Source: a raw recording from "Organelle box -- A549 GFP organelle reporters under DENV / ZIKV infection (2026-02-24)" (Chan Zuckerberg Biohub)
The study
Live A549 human lung adenocarcinoma cells, each well carrying one GFP-tagged organelle marker, were imaged in 3D every 6 hours on a spinning-disk confocal in two uninfected wells, a Dengue-virus well and a Zika-virus well. The collection allows one organelle marker to be compared across these conditions.

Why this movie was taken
It is one of 17 uninfected control fields for this marker (wells A5 and B5); this one is from well B5. Left panel: GFP-tagged RAB11A, a marker for recycling endosomes, in grey. Right panel: label-free phase of the same field, one plane, reconstructed from brightfield. There are only 4 frames, at 0, 6, 12 and 18 h after the first frame; 0.352 µm per pixel as stated. GFP is a maximum projection that may not span the whole cell depth, is reduced in size and shown with gamma 0.7, and the brightest parts can saturate. Contrast is fixed, with no added correction for bleaching, drift or focus. Cells can move, divide or detach unseen between frames. Virtual-stain channels are not shown. Nobody chose the field for what it shows, so it may be uneventful.

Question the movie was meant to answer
What do RAB11A signal, cell shape and cell number look like over 18 h without virus, as a baseline for the infected wells?

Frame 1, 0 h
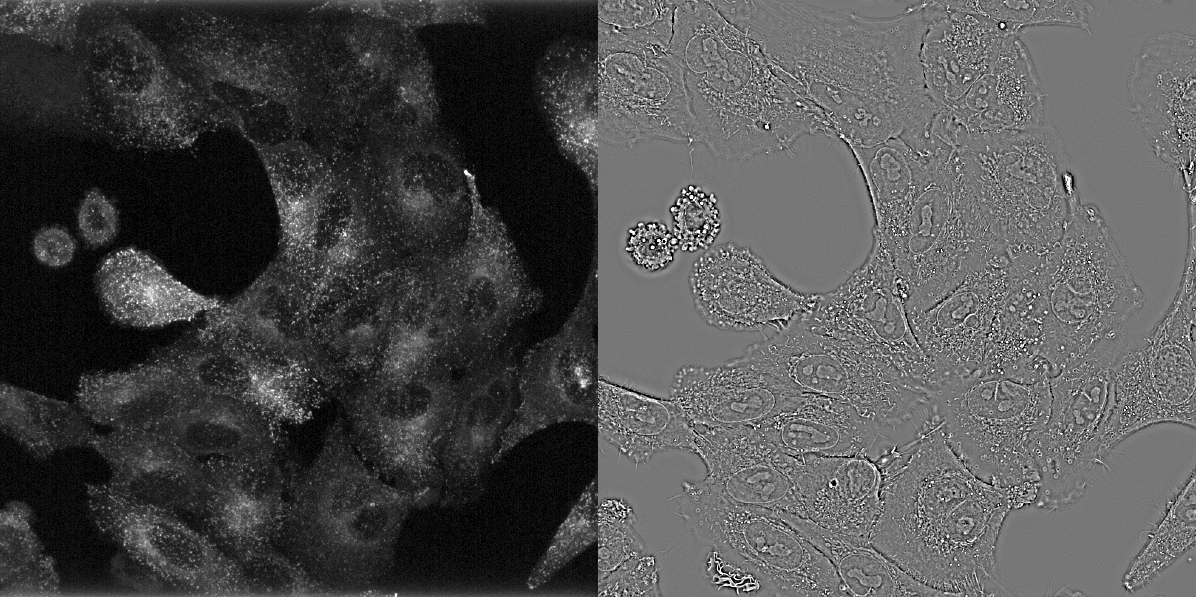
These A549 lung carcinoma cells form a patchy epithelial sheet, and each carries GFP-tagged RAB11A, a small GTPase that cycles between cytosol and recycling endosome membranes. In its GTP-bound form, RAB11A recruits effectors and motor adaptors that carry internalised receptors and integrins back to the plasma membrane, often from a compartment near the centrosome. Uninfected cells set the baseline here: how RAB11A distribution, cell shape and number drift over 18 h without virus.

At the start the recycling system looks intact. RAB11A marks many separate puncta through the cytoplasm, and in several cells they crowd into a hazy cluster beside the nucleus, probably the pericentrosomal recycling compartment, while the nuclei stay comparatively dark. Signal varies between neighbours, through expression level or cell thickness; the bright, teardrop-shaped cell tethered to the sheet by a narrow tail is probably thicker than its spread neighbours.

Most cells are flat and adherent, with clear nuclei and nucleoli in phase. They border open substrate, about a quarter of the field, and the smooth concave edge of one gap suggests contractile tension along it. Two small, rounded cells beside the teardrop cell look granular because beads, probably membrane blebs, cover them; both hold RAB11A. In other work, blebs appear in spreading, cytokinesis and apoptosis alike (PMC6391022), so the pair may be dying, poorly attached or recently divided, and one frame cannot decide.

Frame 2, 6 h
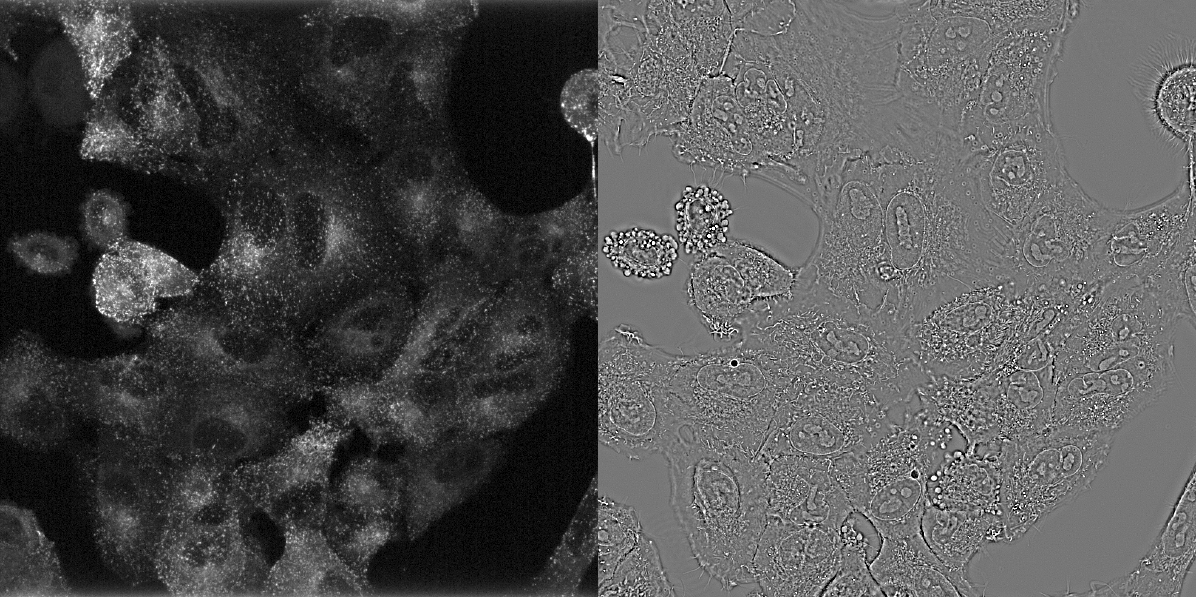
The sheet has remodelled by migration and spreading while its recycling system stayed organised. Cells have narrowed the gap beside the teardrop cell to less than half its area and bridged the open substrate toward the right-hand neighbours, although the gap at the lower right widened a little; overall, open substrate falls from about 24% to 17% of the field. The upper-right gap keeps a smooth concave edge, which fits tension along that margin. RAB11A still marks scattered puncta and juxtanuclear clusters at the same mean brightness over the cells, so they changed position without an obvious collapse or dispersal of recycling endosomes.

At the right margin, a cell has rounded up on radiating fine fibres, probably retraction fibres of mitotic rounding, though it is cut by the field edge and no chromosomes are resolved. The teardrop cell's place now holds two bright, abutting lobes. Each has its own RAB11A cluster and a line of puncta separates them, where one main cluster stood before. That favours a recent division; but phase outlines a nucleus only in one lobe, so a second, previously hidden cell remains possible.

The two granular cells still carry surface blebs and hold RAB11A, but together cover about a third more area; one has elongated, and one now shows a juxtanuclear RAB11A cluster. Partial, slow spreading by stressed but living cells fits better than rapid death.

Vesicle-rich cells also border small new openings lower in the sheet, possibly local retraction or damage.

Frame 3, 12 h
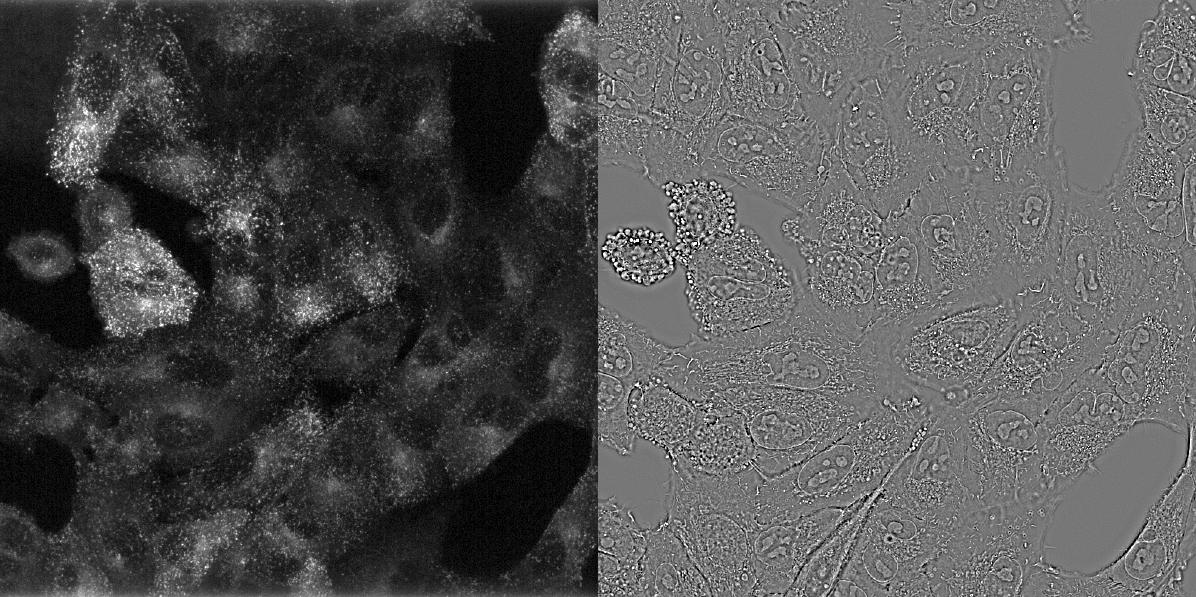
Migration and spreading keep closing the sheet, and cells repack where they meet; open substrate is down to about 9% of the field. The small openings lower in the sheet have largely filled, so the damage suggested at 6 h was temporary or minor, and the lower-left gap, open since the start, keeps shrinking. The rounded right-margin cell is gone, and bright, spread cells occupy its place. That fits respreading after mitosis, but 6 h sampling cannot link them as daughters.

The two bright lobes now form one broad, angular RAB11A-rich area, about half again as large at similar brightness, as expected if they flatten. Phase resolves two complete nuclei lying side by side within it, and each has a RAB11A cluster on its outer side. A single folded cell is therefore unlikely: this is a pair of closely apposed cells or one binucleate cell, probably the product of a division, since no clear border crosses it.

Across the narrowing gap, more compact cells hold distinct RAB11A clusters, probably because recycling endosomes gather around the centrosome while peripheral puncta persist. The two granular cells persist, beaded and RAB11A-positive but larger again. One has flattened against the angular area and keeps a juxtanuclear RAB11A cluster; the other stays compact. Twelve hours without lysis, with slow enlargement and an organised recycling compartment, point to chronic stress or delayed spreading more than to active death.

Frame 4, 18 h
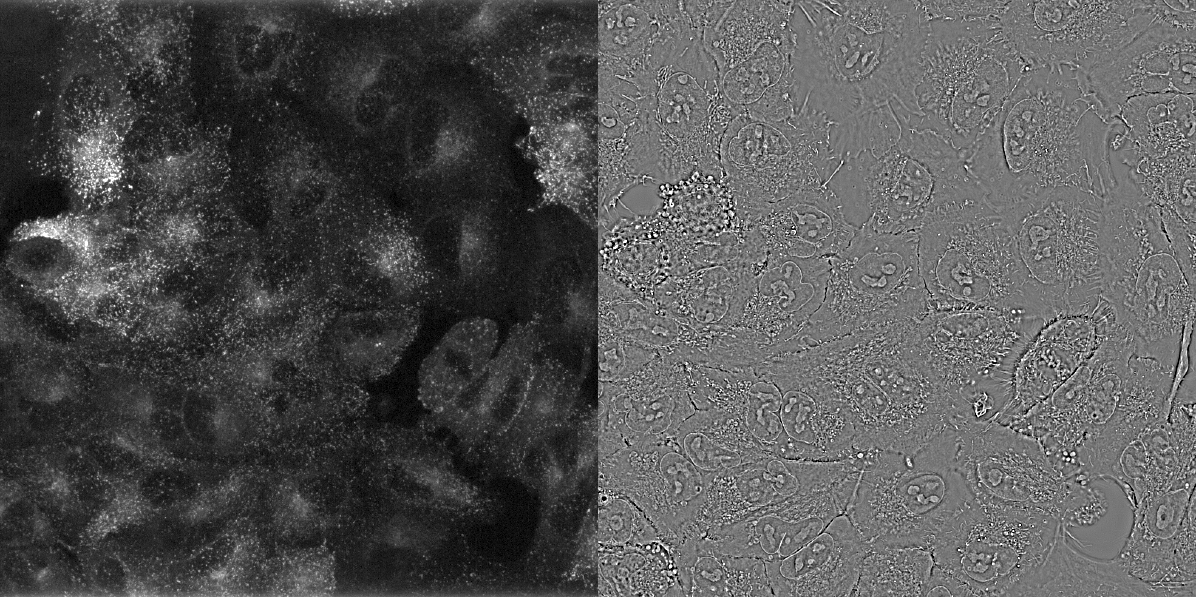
The cells have nearly completed a continuous sheet. Spread cells and thin lamellae now cover the large upper gap, the lower-left opening has filled, and only small pockets remain, at the lower right and beside the granular cells, about 1% of the field. The mean RAB11A signal over covered area is unchanged since 0 h, so the brighter field reflects coverage, not more RAB11A per area. Countable nuclei have risen from roughly 30 at 0 h to roughly 50, through division, immigration or both.

Right of centre, an elongated cell appears to be in mitosis. It has drawn in its edges, leaving fine retraction fibres. No nuclear envelope surrounds a dense granular band about 10 µm long across its middle, with clear zones on both sides; RAB11A is excluded from the band. This is most likely a metaphase plate, though nothing labels DNA. RAB11A puncta are scattered through this cell with no juxtanuclear cluster, as if its recycling compartment had dispersed for division. In other work, cells entering mitosis take apart focal adhesions, which allows such fibres and rounding (PMC9106588).

The angular RAB11A-rich area is no longer compact: its puncta now spread through a broader, flatter area merging with the sheet. Phase shows two nuclei there with a border between them, which fits two separate cells, if these are the same nuclei. RAB11A-rich cytoplasm also curves around one granular cell. Both granular cells persist, broader and in contact with or overlapping neighbours, still beaded. Elsewhere RAB11A keeps its punctate and juxtanuclear pattern.

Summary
RAB11A cycles between cytosol and recycling endosomes, helping return internalised receptors and integrins to the surface of these A549 cells, a supply that migrating and spreading cells need. At 0 h the cells form a patchy sheet, with RAB11A in scattered puncta and hazy juxtanuclear clusters, probably around the centrosome. By 6 h the cells have moved and bridged part of the open substrate, while one cell at the right margin has rounded up on fine fibres, probably for mitosis. Small openings low in the sheet at 6 h have largely filled by 12 h, and spread cells occupy the rounded cell's place. By 18 h spreading, repacking and probably division have made the sheet nearly continuous, apart from small pockets, and one cell shows what is most likely a metaphase plate, with RAB11A scattered around it. The teardrop cell became two lobes with separate RAB11A clusters, then an angular area with two nuclei, which flattened into the sheet by 18 h; division is the likeliest reading. Two blebbed, granular cells stayed RAB11A-positive and enlarged slowly without flattening fully. Outside the mitotic cell, the punctate and juxtanuclear pattern persisted throughout.

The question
Largely, for this field. Open substrate falls from about 24% to 17%, 9% and about 1%, while the mean RAB11A signal over the cells stays within about 4%. All four frames show puncta, juxtanuclear clusters, nuclei mostly darker, and strong differences between cells. A steady mean gives no sign of bleaching or induction, though thickness, focus and expression could offset each other. Spread cells dominate, but mitotic rounding (6 and 18 h), persistent blebbing and gap closure occur without virus, so none of these alone would indicate infection. Cell number is less certain: countable nuclei rise from roughly 30 to roughly 50, but lobed or overlapping nuclei blur the count, and migration and division cannot be separated at 6 h intervals. Two other control fields, one from each uninfected well, also close their gaps (from 20 to 30% open to under 3%) with signal changes under about 10%. A Dengue-well field likewise closes and contains granular cells, so closure and granularity do not discriminate.

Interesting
1. The granular cells enlarge between 0 and 12 h, and one forms a juxtanuclear RAB11A cluster by 6 h. Delayed spreading of blebbing but living cells, or slow, swelling death, could explain this; the enlargement is fairly clear, its cause is not. Membrane-impermeant dye, a caspase reporter and minute-scale imaging would distinguish these.

2. At 18 h RAB11A-rich cytoplasm curves around one granular cell. A neighbour may be engulfing it, but simple overlap is equally plausible in projection; confidence is low. Membrane and acidic-compartment dyes in 3D, followed over time, would test for an enclosed, acidifying cell.

3. RAB11A clustering differs markedly between cells: at 18 h one upper-left cell has a dense cluster, while the probable metaphase cell has only scattered puncta. Cell-cycle stage may therefore explain part of the variation, alongside centrosome position, cell thickness or reporter expression; one mitotic cell cannot settle it. A DNA label, a centrosome marker and minute-scale imaging would show whether clusters disperse at mitotic entry and re-form afterwards, and transferrin pulse-chase would show whether clustered cells recycle cargo differently.

